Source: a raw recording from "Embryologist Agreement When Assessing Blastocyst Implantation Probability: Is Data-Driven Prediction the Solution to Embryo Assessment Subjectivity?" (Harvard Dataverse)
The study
The deposit holds 143 time-lapse recordings, each of one human IVF embryo in a microwell. Embryologists and a computer model graded the videos for implantation probability, to examine how far assessors agree. There are no treatment or control groups. This embryo's grade and outcome are not given.

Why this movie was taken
It is one of the recordings in that collection and was not chosen for any particular event, so it may be uneventful. It shows one living embryo in label-free transmitted light (grey) at one focal plane; there is no fluorescent marker. The large ring is the wall of the well. The incubator is EmbryoScope-type (inferred). There are 477 frames, about 15 min apart (slightly uneven), from 0.2 h to 119.3 h on the instrument's clock; frame 100 = 25.0 h, 200 = 50.0 h, 300 = 75.0 h, 400 = 100.0 h. Clock zero is probably insemination (inferred). Insemination method, culture conditions and pixel size are unknown. Corner labels were blanked, the image was shrunk to 360 px and no registration was applied; a final part with no embryo in view was cut. Abrupt whole-field changes of position, focus or brightness are probably from the instrument or dish handling.

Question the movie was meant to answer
What changes can be seen in this embryo over the recording, and when does each occur?

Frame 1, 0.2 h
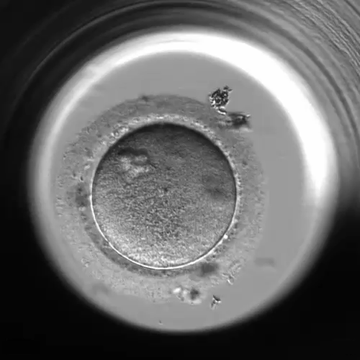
This is a single human egg, probably inseminated very recently, still enclosed in its zona pellucida, the thick glycoprotein coat that sperm must cross in conventional IVF and that later holds the blastomeres together. At fertilization, sperm-triggered calcium oscillations normally release the egg from its metaphase II arrest; it extrudes a second polar body, and two pronuclei form, then break down before the first mitosis at around a day. Early cleavages run largely on maternal RNA and protein, the embryonic genome takes over mainly around the 4- to 8-cell stage, and compaction and blastocyst formation follow by about day 5. The recording is long enough to time these steps in this embryo, without any perturbation.

For now the egg is one undivided cell with a smooth, round membrane and densely granular cytoplasm, and it nearly fills the zona, leaving little perivitelline space. I see no pronuclei, as expected this early, and no clear polar body, though one could lie out of focus, so neither maturity nor fertilization can be confirmed. An irregular patch near the cortex interrupts the granularity; it could be a vacuole, an organelle cluster or an overlying polar body. Small clumps on and beside the zona are probably leftover cumulus cells or debris.

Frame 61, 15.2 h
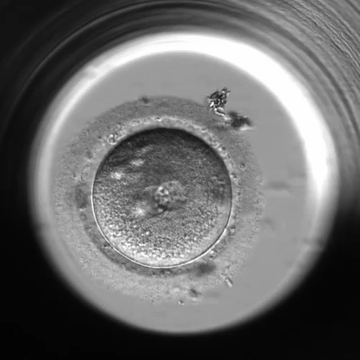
The egg has been activated and has become a zygote: a pronucleus is faintly visible from about 6.8 h, distinct by 10.2 h, and near the cell centre by 12.7–15.2 h. The dark-rimmed bodies inside it are probably nucleolar precursor bodies. A second curved outline lies against it from about 9 h, and by 15.2 h the combined outline looks lobed, probably two pronuclei overlapping along the viewing axis. This plane cannot confirm two, so normal fertilization remains unproven. In other zygotes, microtubules and dynein draw pronuclei together and inward, and DNA replicates meanwhile; the inward drift here fits that.

Earlier, by 1.5 h, the egg had narrowed by about 5% and a second pale patch appeared and then persisted. This could mark second polar body extrusion, with both patches perhaps being polar bodies lying over the egg out of focus, though vacuoles remain possible. By 12.7–15.2 h, part of the cortex looks clearer, suggesting that organelles are moving inward. The pronuclear envelopes are still intact, and the cell has not divided.

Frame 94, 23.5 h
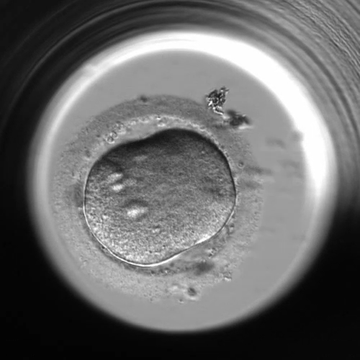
The zygote has finished its pronuclear stage and is now dividing for the first time. From 15.2 to 20.7 h the pronuclei stay near the cell centre. Two overlapping outlines become easier to trace, with nucleolar precursor bodies clustered where they meet, which strengthens the two-pronuclei reading without excluding another out of focus. In other human zygotes, nucleoli and chromatin gather at this interface before the parental genomes meet on the spindle.

The envelopes break down between 21.0 and 21.5 h: outlines and nucleolar bodies fade and vanish, and the granular cytoplasm spreads more evenly, with the clearer cortex fading. This marks mitotic entry, probably driven by CDK1–cyclin B. The spindle and chromosomes are not visible.

By 23.5 h the cell has elongated and indents on opposite sides, as expected of an actomyosin ring tightening between separating chromosome sets. The furrow is shallow, so the daughters remain joined. The pale patches persist through breakdown, so they are not pronuclei; polar bodies or vacuoles remain possible.

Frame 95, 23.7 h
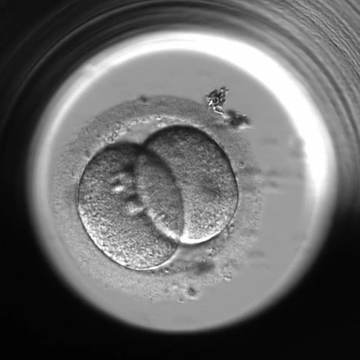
The zygote has cleaved into two blastomeres. In about 15 minutes the shallow furrow has deepened so far that each daughter shows its own rounded outline, with sharp clefts at both ends of the division plane. The contractile ring probably pulled membrane inward while new membrane was added along the cut. A thin midbody bridge could still join the cells, so final separation cannot be confirmed. This puts the two-cell stage at 23.7 h, a little over 2 h after pronuclear breakdown.

The daughters look similar in size, share the granular cytoplasm and show no obvious fragments. The lens-shaped region where their outlines overlap suggests that the division plane is tilted to the viewing axis. No nuclei are visible yet; envelopes normally re-form around the separated chromosomes soon after division.

The pale patches now lie over one blastomere beside the cleft and moved little while the cell reshaped. This fits polar bodies resting on the surface, but does not exclude vacuoles.

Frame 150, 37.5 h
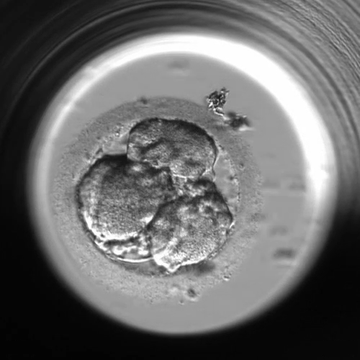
The embryo spends about 12 hours as two cells, and then both blastomeres cleave within about an hour. From 26.0 to 33.0 h the blastomeres stay pressed together with broadly overlapping outlines, probably replicating DNA and preparing for mitosis, though I cannot resolve nuclei. By 35.2 h their overlap has shrunk and the cleft has sharpened, which suggests that rising cortical tension is rounding them before division.

One blastomere cleaves between 36.0 and 36.3 h: a rounded daughter appears, with a second smooth-edged profile partly beneath it against the zona. The other blastomere ruffles at 36.8 h and has split into two by 37.0–37.3 h. At 37.5 h the embryo is therefore most likely at the four-cell stage, although only three large profiles are fully visible; the vesicle-filled region beside the zona is probably the hidden fourth cell. The surfaces are lobed and ruffled, and small blebs fill the gaps. This probably reflects strong cortical contraction during cytokinesis. Blebs can be reabsorbed, so whether they become lasting fragments is not yet clear. The pale patches can no longer be identified confidently, leaving their identity unresolved.

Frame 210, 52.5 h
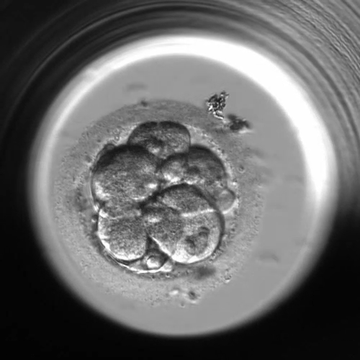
The embryo pauses for about twelve hours, then enters its third round of cleavage. By 40.0 h the ruffled blastomeres have smoothed and rounded, as expected when cortical contraction relaxes after cytokinesis. Many blebs seem to have been reabsorbed, but small vesicles beside the zona persist to 52.5 h, so some are probably lasting fragments. Until 47.5 h the cells stay broadly pressed together, probably replicating DNA; a faint round outline in one at 42.5 h could be a nucleus.

The largest blastomere rounds up by 48.3 h, and a second smooth outline appears beneath it at 48.5 h, probably the hidden fourth cell. Between 49.0 and 49.5 h surfaces ruffle and a deep cleft opens across this region, probably the largest blastomere dividing. Another blastomere splits into two rounded cells between 50.8 and 51.0 h. By 52.5 h at least five, probably six or more, smaller cells are visible. Total volume barely grows: cleavage partitions existing cytoplasm. One large rounded cell contains a clear area with irregular dark bodies, perhaps a vacuole or overlying fragments. Genome activation may be under way, but this imaging cannot show it.

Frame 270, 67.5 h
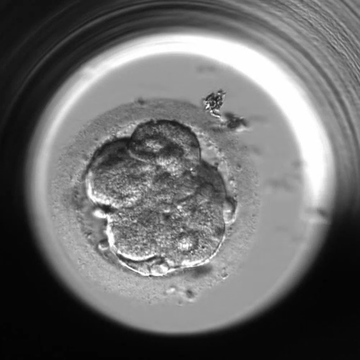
The embryo completes another division, then stops visibly cleaving, and its blastomeres begin to press together, probably the first, incomplete phase of compaction. The large rounded cell splits between 53.3 and 53.8 h into a more central cell and a smaller one beside the zona. Its clear area with dark bodies disappears as it divides, which argues against a lasting vacuole. At 55.0 h at least seven cell profiles, perhaps eight, are separated by clear clefts. Between 57.5 and 65.0 h the cells flatten against each other: internal boundaries fade and the lower and side contours join into a smoother outline, although one cell keeps bulging out. In other human embryos, compaction depends on actomyosin tension at outer surfaces together with cadherin adhesion between cells. Interphase spreading after cleavage could also contribute here, as it did in earlier rounds.

From 66.0 to 67.5 h the contacts partly loosen. A notch opens between two cells, with small vesicles beside it, and the bulging cell is again sharply outlined. Rounding before the next mitoses would explain this, as would unstable early adhesion; I see no division completed during the loosening.

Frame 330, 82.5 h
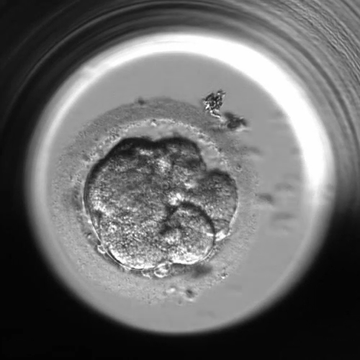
The embryo compacts strongly, then loosens again as it enters another round of cleavage. At 70.0–72.5 h the blastomeres are still separate rounded profiles. They flatten together by 75.0 h, and by 77.5 h the notches have closed and internal borders have nearly vanished within one smooth outline. This is more complete than the earlier episode, making true compaction more likely than ordinary interphase spreading. Contractile actomyosin at the outer surfaces probably draws the cells together, while cadherin adhesion helps hold the contacts. Vesicles collect around the compacted mass at 77.5–80.0 h, so some fragments appear to be left out or squeezed aside.

A notch reopens at 79.3 h, and by 80.5 h one cell has rounded out of the mass; it splits into two lobes between 80.8 and 81.3 h. A large granular cell, sharply rounded at 81.0–81.3 h, is replaced by two profiles at 81.5 h, probably another division. Mitotic rounding, which weakens contacts, is therefore a likely cause of the loosening. In one series about 60% of human morulas loosened and recompacted, though only about a quarter of those did so with further division (PMC9883889). By 82.5 h most cells are flattening again, but two rounded cells still stand out beside the mass. No blastocoel is visible.

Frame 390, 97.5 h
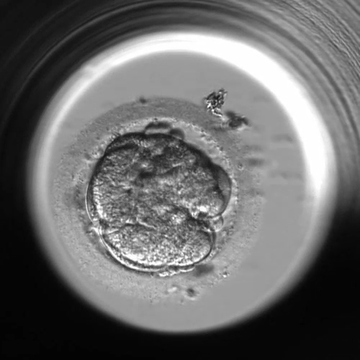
The embryo compacts again, this time into a longer-lasting morula, but without including every cell. The separated cells flatten into a lobed mass by 85.0 h. Its outer notches largely fill in by 90.0 h, and by 92.5–94.0 h it is a smooth, nearly round body with few readable internal borders. Cortical actomyosin tension and cadherin adhesion probably strengthened together. From about 90.5 h one large granular cell or cell group lies outside as a crescent with a sharp boundary, along with small vesicles: partial compaction. In other human embryos, cells excluded in this way have carried partial genome losses after abnormal early mitoses (PMC5575028), but chromosomes cannot be judged here.

From 94.5 h dark clefts reopen between wedge-shaped cells inside the still-smooth outline, so contacts loosen internally first; small fluid spaces could look similar. Between 96.8 and 97.5 h a deep cleft sets off a large lobe at the surface, while the crescent shrinks to a small, smooth bulge. Rotation, renewed loosening or reincorporation of the excluded material could explain this. A thin pale rim borders part of the mass, and clear blisters bulge at its edge. These may be early fluid pockets, blebs or thin cell margins; no definite blastocoel has formed.

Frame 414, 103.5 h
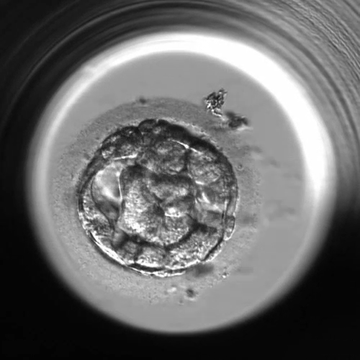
The embryo has begun cavitating, turning from an uneven morula into an early blastocyst. First the mass loosens again: by 98.5 h the large lobe at its edge appears as two rounded lobes, perhaps a division, and the outline is most lobed at 98.5-99.5 h. From 100.5 h the clefts fill in, and by 101.5-102.5 h outer cells form a thin, smooth rim around granular inner cells, with pale areas between them.

By 103.5 h a sharply bounded clear pocket lies between rim and inner cells, with smaller clear spaces opposite, so several cavities may be forming before merging. In other mammalian embryos, trophectoderm pumps sodium inward through Na+/K+-ATPase, water follows, and tight junctions hold the fluid. The embryo has also enlarged to nearly fill the zona, as fluid uptake predicts. The central cells may include the future inner cell mass, but their fate is not visible. Small vesicles remain outside the rim, so some fragments were excluded.

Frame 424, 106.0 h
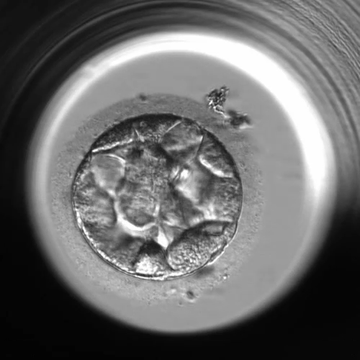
The embryo is expanding as an early blastocyst: fluid is probably accumulating between its cells faster than it leaks out. Its diameter grows by roughly 7% in 2.5 h, about 20% in volume if it is near-spherical, supporting cavitation. Between 103.5 and 105.5 h the lobed outer cells flatten and the outline becomes a smooth circle pressed against the zona, as expected when internal pressure stretches a sealed epithelium.

Clear spaces widen beside and below the granular central cells, which remain linked to the rim by thin partitions, so the cavity looks divided rather than single. The first clear pocket does not simply enlarge: it becomes shorter and rounder by 106.0 h. Neighbouring cells may be reshaping it, or it may be a swollen cell or vacuole, so its identity as blastocoel is less certain than I suggested.

Two coarse granular masses with sharp inner borders persist at the periphery. They could be thick trophectoderm cells or excluded cells squeezed against the zona. A distinct inner cell mass cannot yet be identified.

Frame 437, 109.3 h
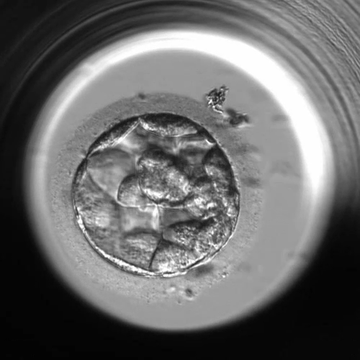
The early blastocyst keeps expanding, then partly collapses and has not yet refilled. Until about 107.8 h its outline widens by about 5%, and the clear space beneath the central cells grows from a crescent into a broad pocket, as expected if fluid is still being pumped in. The earlier rounded pocket enlarges again too, favouring a blastocoel compartment over a swollen cell.

By 107.8 h one granular flank cell stands out as a rounded profile, and between 107.8 and 108.3 h that flank retracts. Its cells thicken into rounded lobes, the clear space beside them largely disappears, and the diameter falls by about 7%, roughly a fifth in volume if near-spherical. The speed suggests fluid escaping through a briefly opened junction, perhaps at this rounding, possibly dividing or contracting, trophectoderm cell. The pockets on the opposite side persist, so the cavities may not be fully connected.

By 109.3 h the flank has spread back toward the zona, but the embryo is no wider than at 108.3 h, so resealing is possible while net refilling is not yet evident. The central granular cells have gathered into a compact, lobed cluster, still tethered by thin partitions. It is a plausible inner cell mass, but unproven.

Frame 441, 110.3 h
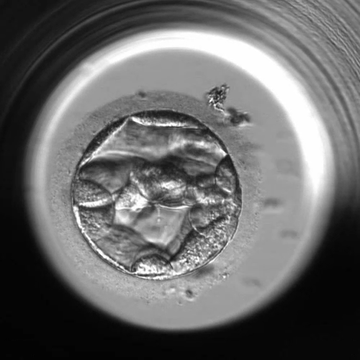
The blastocyst begins to refill after its partial collapse, so the leak has probably resealed and ion-driven fluid uptake again exceeds loss. Its diameter grows by about 4% in an hour but remains some 3–4% below the pre-collapse peak, and the lobed cells on the collapsed flank flatten into a thick granular layer against the zona, as expected of an epithelium stretched by rising pressure.

The filling is uneven. The space below the central cells opens into a wide, tapering cavity, with the partition crossing it thinning and largely disappearing by 110.0 h; two compartments may have merged. On the opposite side a broad cavity widens and the earlier rounded pocket is squeezed flat, which suggests that pressures still differ between compartments.

The central cells flatten into a band tethered to both flanks, making the inner cell mass less distinct than it seemed at 109.3 h. Two peripheral cells bulge inward as domes from about 109.5–109.8 h, perhaps by mitotic rounding or resistance to stretch; no division is visible.

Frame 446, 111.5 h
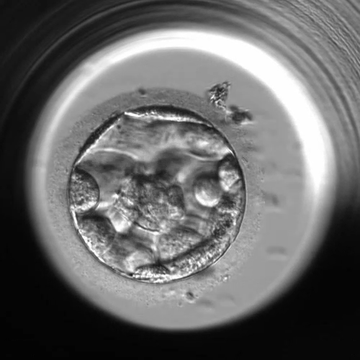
The blastocyst keeps expanding while its central cells draw together and lose some of their links to the wall. Its diameter grows by about 4%, or roughly 12% in volume if near-spherical, so fluid uptake still exceeds leakage and the earlier leak seems well sealed.

From 110.8 h the flattened central band thickens into a lobed cluster, and fluid-filled gaps open between it and both flanks. Rising pressure probably pulls apart weak contacts while cell adhesion holds the cluster together. This strengthens the case for an inner cell mass, though no marker confirms it.

The clear space below shrinks from 111.0 h as the cluster moves into it and a new partition appears. Since the embryo is still enlarging, fluid has probably shifted between compartments, or cells have moved into focus.

A smooth, rounded cell or vesicle separates beside the cluster, and one flank cell rounds inward. Mitotic rounding is possible, but no furrow is visible. The lower domed cell instead flattens, favouring stretching there.

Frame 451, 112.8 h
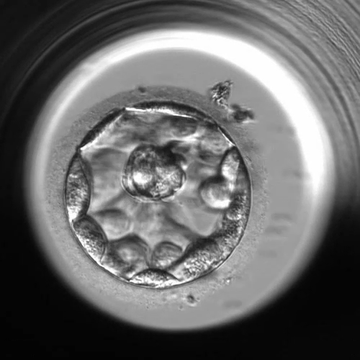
The blastocyst expands quickly while its central cells give up most of their broad lower contact and condense into a ball. Its diameter grows by about 6% in 1.3 h, nearly 20% in volume if it is near-spherical, so fluid is entering well ahead of any leak.

The cluster first pulls away from one flank by 111.8–112.0 h, then lifts off the lower wall between 112.3 and 112.5 h. By 112.8 h it is smaller in profile, smooth-edged and shifted toward the upper wall, where a dark extension probably marks an anchor. The release is probably incomplete: blurred strands still run from beneath the ball to the lower wall cells. Cavity pressure probably broke the weak contacts and stretched others into tethers, while cell adhesion and cortical tension rounded the group. This makes an inner cell mass more likely, although some apparent shrinkage could be rotation.

The partition below thins and a broad cavity opens, suggesting that compartments have merged. The flank cell that had rounded inward now flattens without dividing, weakening the mitotic reading; the smooth vesicle-like body persists beside the opposite flank.

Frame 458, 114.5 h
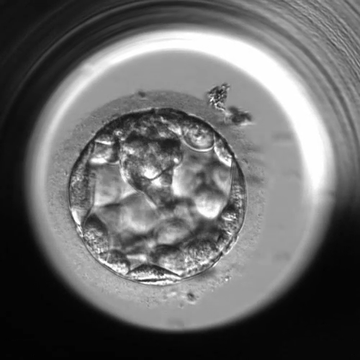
The blastocyst expands a little further, then partly collapses a second time. To about 113.8 h its diameter grows some 3–5% while the central cluster moves up against the upper wall. There it sits as a broad, granular mound beneath the trophectoderm, strengthening the inner cell mass reading. Its dark anchor probably shortened, although rotation could contribute. Blurred strands still fan from beneath it to the lower wall, clearest at 113.3–113.8 h, so it remains tethered there.

Upper wall cells thicken from 113.0 h, before the collapse, perhaps through contraction or mitotic rounding. A small decrease at 114.0 h precedes the main fall by 114.3 h, when the upper wall pulls off the zona, leaving a crescent gap, and the cavity crowds with cells. The diameter falls about 10% from its peak, roughly a quarter in volume, probably through a junctional leak; clinical time-lapse work has called losses below half the volume contractions rather than full collapses (PMC6993169). By 114.5 h the gap has closed although the embryo is no wider, so the zona has probably recoiled elastically as the embryo reshaped; refilling is not yet evident.

The cluster becomes lobed and tapers toward the lower cells, as expected if its tethers shorten while the cavity slackens.

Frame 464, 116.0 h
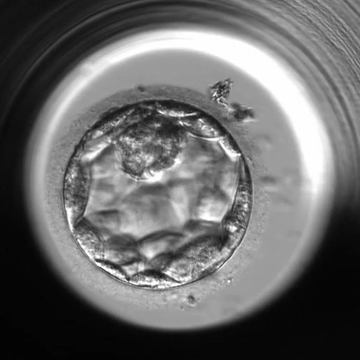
The blastocyst refills from its second collapse, and its central cells release a broad lower attachment. Diameter grows by about 8% in 1.5 h, roughly a quarter in volume if near-spherical, bringing it close to its pre-collapse size. Steady refilling implies that the trophectoderm has resealed and its fluid pumping again exceeds leakage.

At 114.8 h the cluster's tapered tail still reaches the lower cells, stretched to a thin, straight edge as if under tension. By 115.0 h it has shortened into a rounded cap, so that contact probably gave way and cortical tension drew the cells in. The collapse may have drawn the cluster and lower wall together for a time before refilling pulled them apart again.

By 116.0 h the cluster is a compact, granular mound under the upper wall, the clearest inner cell mass candidate so far. Faint strands crossing the cavity from its cap at 115.5–116.0 h could be residual tethers or out-of-focus wall-cell borders. The domed trophectoderm cell beside it flattens without visibly dividing, favouring stretch over mitosis.

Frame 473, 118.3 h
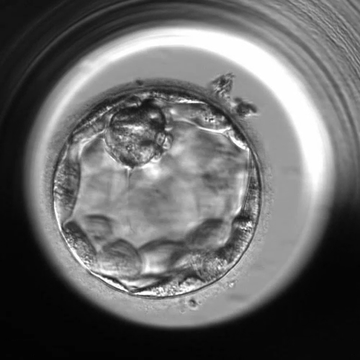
The blastocyst expands steadily without another collapse. Its diameter grows by about 9% in 2.3 h, roughly 30% in volume if near-spherical, so the trophectoderm seal is holding while fluid uptake exceeds leakage. The zona stretches and thins around it, and wall cells on the flanks flatten.

The inner cell mass candidate condenses into a smaller, sharply bounded ball on a narrower attachment, probably through adhesion and cortical tension. From 116.8 h its tip draws into a point; by 117.3 h this carries a short spike that continues as a very faint thread, fades at 117.8–118.0 h, then reappears as a longer thread at 118.3 h. A residual tether drifting through focus would explain this, and so would new outgrowth. Similar cytoplasmic strings between inner cell mass and trophectoderm were seen in about 79% of blastocysts in one clinical series (PMC9366165).

Small rounded bodies accumulate beside the ball, perhaps blebs or extruded fragments. A new boundary crosses a granular lower wall cell from 116.8–117.3 h; division is plausible, but sliding cells could look similar.

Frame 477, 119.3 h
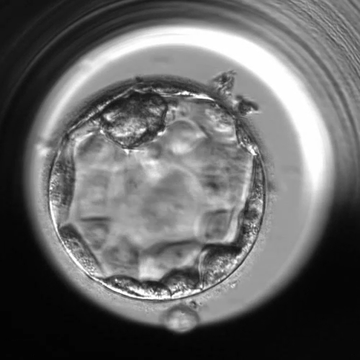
The blastocyst keeps expanding as the recording ends, and may be starting to push through its zona. Its diameter grows by about 4% in an hour, so fluid uptake still exceeds leakage. A rounded body appears just outside the lower zona at 118.8 h, reaches nearly full size by 119.0 h and barely changes by 119.3 h. It could be a trophectoderm bleb squeezed through a weak point, an early sign of hatching. However, I see no gap in the zona or neck joining it to the wall, and another small bright body appears outside a different part of the zona at 118.5–118.8 h, so loose vesicles drifting into view remain at least as likely.

The inner cell mass candidate flattens into a broader mound closer to the upper wall. Its thread stays long until 119.0 h, then shortens to a stub by 119.3 h. The thread may have broken or retracted, though rotation out of focus could explain both changes.

A granular lower wall cell stands out as a thick dome behind a sharp border. This confirms separate neighbours there, but not that they arose by division.

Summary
A fertilized human egg first divides its own stored cytoplasm, then builds a sealed epithelium that pumps fluid. Here pronuclei were distinct by 10.2 h and broke down between 21.0 and 21.5 h. Two cells had formed by 23.7 h, very probably four by 37.3 h, and at least seven by 53.8 h, with little total growth. The blastomeres flattened together at 57.5–65.0 h, more fully at 77.5 h, and as a morula at 92.5–94.0 h, loosening after each episode and leaving some material outside. The loosening at 80–82 h accompanied further divisions. Clear cavities appeared by 103.5 h. The embryo then widened by more than a third by 119.3 h, thinning its zona, despite partial collapses near 108 and 114 h. Known trophectoderm physiology, Na+/K+-ATPase driving water inward behind tight junctions, explains this expansion, although no molecule was imaged. The central cells lost most of their broad wall contacts, kept some thin tethers, and became a compact mound beneath the upper wall, a probable inner cell mass.

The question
The movie answers the question partly, though most major stages are clear. Pronuclear breakdown (21.0–21.5 h), first cleavage (23.5–23.7 h) and second cleavage (36.0–37.3 h) are well timed. The third round is staggered, with divisions near 49.3, 51.0 and 53.5 h, and at least one, probably two, later divisions fall at 80.8–81.5 h; overlapping cells prevent exact counts. Compaction has no single onset because it loosens and returns between 57.5 and 98.5 h. Cavitation by 103.5 h and expansion in the 112.8 and 119.3 h frames are clear. Normal fertilization, polar bodies, most later divisions, cell fate and hatching remain uncertain. The movie cannot establish implantation potential.

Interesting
Compaction repeatedly loosened, and a large crescent of cells stayed outside from about 90.5 to 96.8 h. Loosening and recompaction are common: about 60% of morulas did so in one series, roughly a quarter of those with cell division (PMC9883889). Division probably explains the 80–82 h episode; weak adhesion or exclusion of abnormal cells could explain the rest. I am confident of the loosening, less so of permanent exclusion. Imaging membranes, chromosomes and E-cadherin in 3D, then sequencing excluded cells, would test it.

The cavity began as several compartments, and the blastocyst twice shrank, by about 7% and then 10% in diameter, then refilled. Local junction leaks, perhaps at dividing cells, are likely but unproven; one flank cell had rounded just before the first. Dye leakage combined with junction and chromosome imaging, in research embryos, could locate them.

The inner cell mass candidate carried a thin thread that lengthened by 118.3 h and shortened by 119.3 h. It could be a residual tether or a new protrusion; strands beneath the cluster at 112.8–114.0 h favour a tether. I am moderately sure it is cellular. Membrane and actin imaging through depth, with laser cutting, could show its connections and tension. NANOG, GATA6 and CDX2 staining would test the mound's identity.

